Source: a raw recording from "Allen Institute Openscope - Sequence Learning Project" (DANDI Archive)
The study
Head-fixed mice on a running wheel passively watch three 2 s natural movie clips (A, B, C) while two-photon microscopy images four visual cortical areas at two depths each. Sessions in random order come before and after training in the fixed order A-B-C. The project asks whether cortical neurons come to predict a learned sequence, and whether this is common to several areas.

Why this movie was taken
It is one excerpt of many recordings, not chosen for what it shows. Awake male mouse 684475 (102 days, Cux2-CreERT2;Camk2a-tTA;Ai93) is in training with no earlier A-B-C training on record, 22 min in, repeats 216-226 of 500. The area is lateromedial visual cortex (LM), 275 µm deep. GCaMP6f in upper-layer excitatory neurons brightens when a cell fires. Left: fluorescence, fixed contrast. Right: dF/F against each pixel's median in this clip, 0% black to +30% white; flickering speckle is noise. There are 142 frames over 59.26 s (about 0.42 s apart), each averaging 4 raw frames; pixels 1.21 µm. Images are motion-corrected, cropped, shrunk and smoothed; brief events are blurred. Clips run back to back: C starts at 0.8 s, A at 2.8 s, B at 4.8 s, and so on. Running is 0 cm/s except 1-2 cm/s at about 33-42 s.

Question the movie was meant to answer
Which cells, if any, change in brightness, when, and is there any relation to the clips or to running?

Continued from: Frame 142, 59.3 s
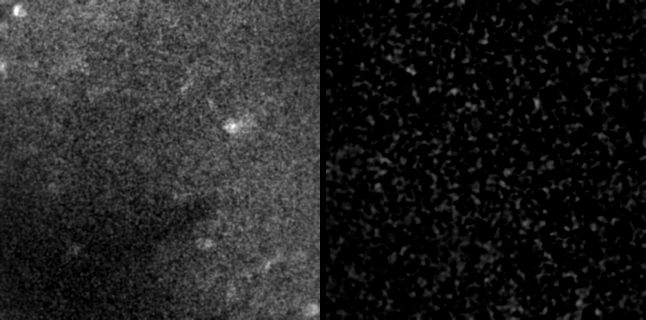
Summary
Upper-layer excitatory neurons in LM combine visual input with input from other cortical areas. Their spikes admit calcium, which GCaMP6f reports, and the signal fades as calcium is cleared. Here the population was mostly quiet, with brief firing passing among small, changing groups. Much weak firing is probably unseen: in the same mouse line, under typical imaging conditions only a minority of one- or two-spike events are detected [PMC8060029].

- Several upper-left and vessel-side structures were active at 9.2-9.7 s, and the upper-left patch outlasted its neighbours until 10.9 s.
- The right-of-centre soma and its branches lit strongly at 16.8 s. An elongated process beside it lit separately at 5.5, 18.5 and 25.6 s.
- The body below the vessel fired at four successive A-to-B changes: 22.7-23.1, 29.0, 34.9 and, weakly, 40.8 s.
- A soma below the upper-left corner cell rose at the end of B at 12.6, 18.5, 36.6-37.0, 48.8 and 54.6 s.
- The right-edge and corner cells were strongly active around 37 s, and the lower-right corner cell from 42.4 s.
- A branching neuron above the centre fired at 47.5 s, and an upper-left body at 55.5 s.
- Activity was almost silent by 59.3 s.

Most events faded within about a second, which fits short bursts.

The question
The movie answers which cells change and when, and it shows a relation to the clips that is unreliable in single cells but clear in the population. Firing repeated with the 6 s A-B-C cycle about 7 standard deviations above cycle-shifted data, and not at nearby periods. Another A-B-C recording from this mouse three days later shows this too; the random-order one from the day before has no such 6 s rhythm.

The upper-left soma rose at the end of five of nine Bs. The body below the vessel marked A-to-B four times running, but not in the first Bs nor at 46.9, 52.9 or 58.9 s. In the random-order recording the same body rose after 5 of 12 As, whether A, C or grey followed, and after no other clip. That favours a sensory response to the end of A over anticipation of B.

Running at about 33-42 s came with about twice the mean number of active structures, but 9-18 s, without running, was as active. One slow run cannot show or exclude an effect.

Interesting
1. *A cell that marks the end of B.* The upper-left soma rose only 1.7-1.9 s into B, and peaked at nearly the same phase three days later. Late-B content or anticipation of C could cause it. In random order it rose weakly, at the end of two of five Bs, which favours content. Confidence is moderate that it is locked to B, and low on mechanism. Test: its response to B across both full random-order sessions, before and after training.

2. *A soma and a process that fire apart.* The right-of-centre soma rose 26% at 16.8 s while the process beside it rose 3%; at 5.5 and 25.6 s the process rose 17-27% and the soma 3-7%. The process may be another neuron's dendrite or a local dendritic event. Confidence is moderate that they are separate signals and low on which. Test: fast volumetric imaging that traces the process to its soma.

3. *Field-wide brightening.* A broad glow rose at 8.8-9.2, 12.2, 25.2-25.6, 30.3 and 32.4-34.0 s. It could be shared neuropil input or arousal. At 12.2 s it was nearly as large over the dark vessel as in bright tissue, so stray light or focus is likelier there; at 9.2 and 32.4 s it was largely confined to bright tissue. Confidence in a neural origin is low. Test: a calcium-insensitive reference label, with pupil and body video.

